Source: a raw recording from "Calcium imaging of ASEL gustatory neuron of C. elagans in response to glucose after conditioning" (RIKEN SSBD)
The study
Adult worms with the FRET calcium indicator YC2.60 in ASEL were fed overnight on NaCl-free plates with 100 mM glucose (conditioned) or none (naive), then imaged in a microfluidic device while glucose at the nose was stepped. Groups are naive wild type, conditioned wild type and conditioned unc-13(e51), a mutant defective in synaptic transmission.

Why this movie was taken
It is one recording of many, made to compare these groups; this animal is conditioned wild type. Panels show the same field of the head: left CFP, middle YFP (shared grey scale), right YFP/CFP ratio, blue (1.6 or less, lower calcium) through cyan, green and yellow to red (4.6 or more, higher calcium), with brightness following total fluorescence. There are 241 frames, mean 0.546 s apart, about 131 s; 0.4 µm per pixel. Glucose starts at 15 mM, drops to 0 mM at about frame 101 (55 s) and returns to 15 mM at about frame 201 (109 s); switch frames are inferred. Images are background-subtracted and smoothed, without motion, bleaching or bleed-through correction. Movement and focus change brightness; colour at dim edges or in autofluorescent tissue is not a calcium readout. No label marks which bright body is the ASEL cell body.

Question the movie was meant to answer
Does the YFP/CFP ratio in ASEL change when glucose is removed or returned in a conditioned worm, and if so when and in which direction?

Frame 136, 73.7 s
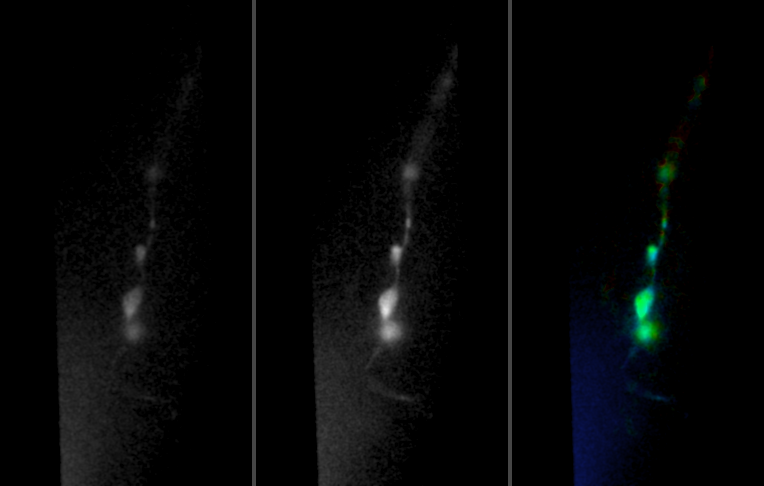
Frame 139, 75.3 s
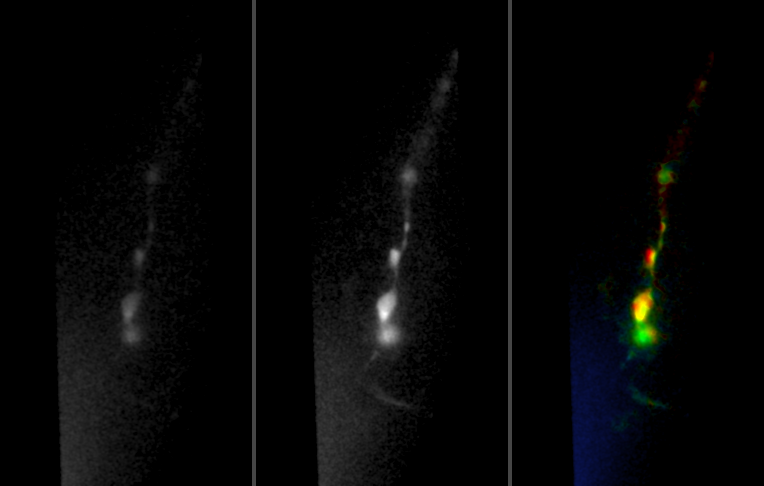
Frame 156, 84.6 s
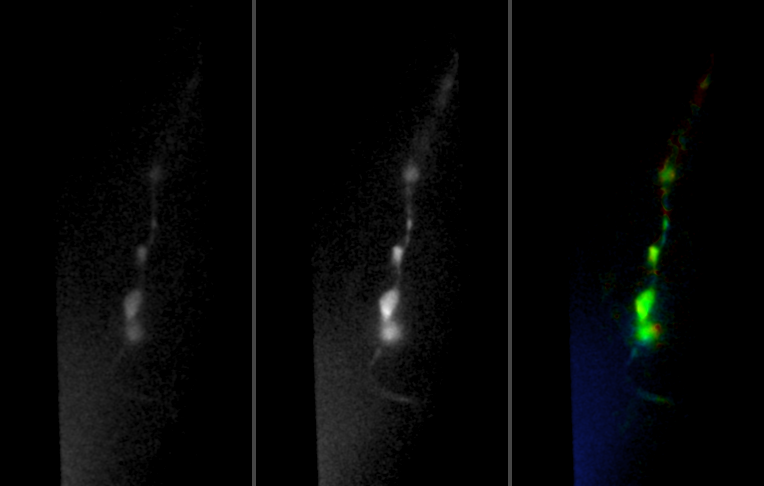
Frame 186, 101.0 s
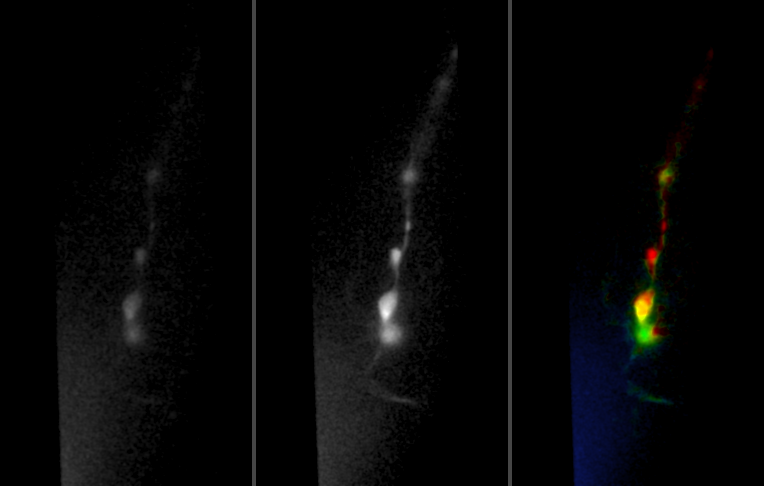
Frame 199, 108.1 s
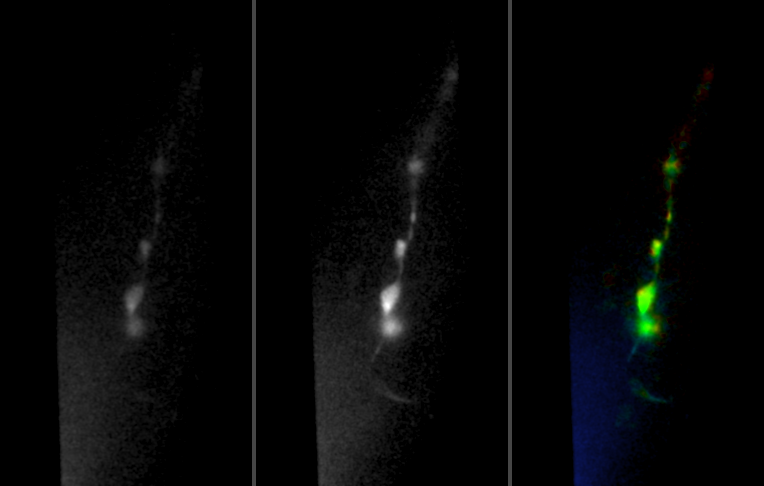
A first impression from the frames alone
Repeated large calcium elevations at constant 0 mM glucose. Seen: after the first elevation the ratio falls to about 2.8 at 73 s, then rises again at about 75-84 s, near 87 s and about 95-108 s, with troughs near 73, 84.6 and 93.9 s and no new step. CFP and YFP move in opposite directions and the 93.9 s trough occurs with the head almost still. The other conditioned wild-type recordings reportedly held a steadier plateau. Inference: a regenerative state in ASEL may switch off and on, or a tonic drive is intermittently interrupted by network or peptide input. ASEL is known to make all-or-none EGL-19-dependent depolarisations to NaCl (PMC6401061), which makes bistability plausible.

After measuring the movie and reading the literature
Taste neuron's sugar-off calcium plateau drops out repeatedly
In one of four glucose-trained worms examined, the high calcium level that a taste neuron holds while sugar is absent fell and recovered several times with no planned change in sugar, but the cause is untested and an unseen leak of sugar is not excluded.

The test that would settle the cause, a marker of the fluid at the nose, does not exist in these recordings, and one kinetic test I relied on came out neutral. What follows is a confirmed single-animal observation with an undetermined cause.

ASEL answers glucose removal with a calcium rise that the source paper says stays high until glucose returns. In this animal the plateau does not hold. The YFP/CFP ratio peaks at 4.79, falls to 3.69, 2.80, 3.24 and 2.70 at about 66, 73, 85 and 94 s, and recovers to 4.2-4.3 between the later dips. Two of four dips undo almost the whole step; two are partial.

The change is in the ratio itself. CFP and YFP move oppositely (detrended r = -0.91), and the dips survive fourfold changes of region size and removal of registration, so smoothing, averaging or display excerpting did not create them. The first large fall was nearly complete before the main head jerk, and the 89-96 s cycle ran with the head still.

None of five other movies shows such drop-outs, including three conditioned wild types. Smaller ratio fluctuations occur at constant 15 mM in the conditioned wild types, with opposite-going channels clear in three of four. The first reader named swings in constant glucose as a refuter. They are present and smaller, which weakens a special glucose-free state. In this animal they also track head position (42% of variance).

Two accounts remain. An internal interruption is favoured at about 55%: no step was planned, dips repeat, and one came with no movement. Accidental glucose re-exposure stands at about 37%: over equal ratio levels the dips fall at -0.35 and -0.30 per second, against -0.31 at true return, so they look alike. The dips stop at 2.7 while true return reaches 1.9, which short pulses could explain. An early fall in the unc-13 movie shows that delivery timing is uncertain.

EGL-19-dependent all-or-none ASEL depolarisation to NaCl (PMC6401061) makes a regenerative mechanism possible, but partial dips and an unseparated ratio distribution do not show switching. The quiet naive and unc-13 baselines are one animal each.

No opened paper reports plateau drop-outs at constant stimulus; the search was limited to open papers. Counting dips in all 13 conditioned and 12 unc-13 raw traces, then repeating with dye in the glucose stream, would decide.

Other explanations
1. Brief unintended glucose re-exposure or unstable flow (about 37%). For: fall speed equals that of true return; no flow marker; one animal; in unc-13 10 the fall starts at about 104-105 s, before the inferred switch; at 15 mM this animal's ratio follows head position (R2 0.42), as a nose in uneven flow might. Against: three recoveries and four dips would need repeated pulses; 0 of 5 other movies have them; the third large dip came with a still head. Troughs stop at about 2.7 while true return reaches 1.9, but short pulses could explain that.

2. Movement or focus artefact (about 3%). Against: CFP-YFP -0.91, still cycle, robust to ROI size. Fast motion changed the ratio by -0.08 to +0.09 in WT 8 main body, but by up to -0.43 and -0.41 in WT 9 and 13.

3. Motor/network-coupled ASEL (subtype of the favoured account, about 20%). For: two dips end near head jerks; 15 mM coupling to head offset here. Against: still third cycle; weak motion lag correlations; coupling at 15 mM not above chance in the other three conditioned WT.

4. Strict two-state switching (subtype, about 10%). For: two-component mixture favoured (BIC 103.5 v 114.2). Against: no histogram gap, autocorrelated samples, 2 of 4 dips partial.

5. Ordinary variability, hidden in other animals by indicator saturation (not exclusive of the above): sensor uncalibrated, so untested.

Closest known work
Nearest opened: PMC6401061 (passages). Same cell: all-or-none, EGL-19-dependent ASEL depolarisation to NaCl, lasting through application; RMD bistability cited. Differs: voltage, NaCl, no self-interruption in the passages read. Left as new: repeated dips of the ASEL calcium plateau during nominally constant 0 mM glucose, in 1 animal.

PMC10503759 (opened): the study itself; reports the plateau, not interruptions.

PMC8429449 (opened, passages): ASEL NaCl desensitisation; no spontaneous cycling in those passages.

PMC7704255 (opened, passages): cites ASE/RMD plateau potentials only.

PMC7834019 (opened, passages): ASER fluctuations tied to external salt changes.

PMC8139836 (abstract only): motor feedback to AIY; a lead only.

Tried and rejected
- 'Dips fall faster than true return': peak slopes suggested it (-0.52 and -0.39 v -0.32/s), but equal-level comparison showed no difference. Withdrawn.
- '15 mM fluctuation in 4 of 4 conditioned WT': ratio variance yes, channel opposition clear in 3 of 4 only. Narrowed.
- Motion/focus as whole cause: rejected by the still cycle and channel opposition.
- Processing: display gamma, smoothing and 8-bit excerpting cannot make opposite-going channels over seconds; dips persist across ROI sizes and without registration. No bleaching correction, but dips recover.
- Origin along the neurite: small, front and bead cross half-maximum within about a frame; rear body up to about 1 s late. Not resolvable. Axon ROI unusable.
- Bimodality: weak.
- A first script failed, rerun as a check. Half-step occupancy not used: confounded by slope and adaptation.

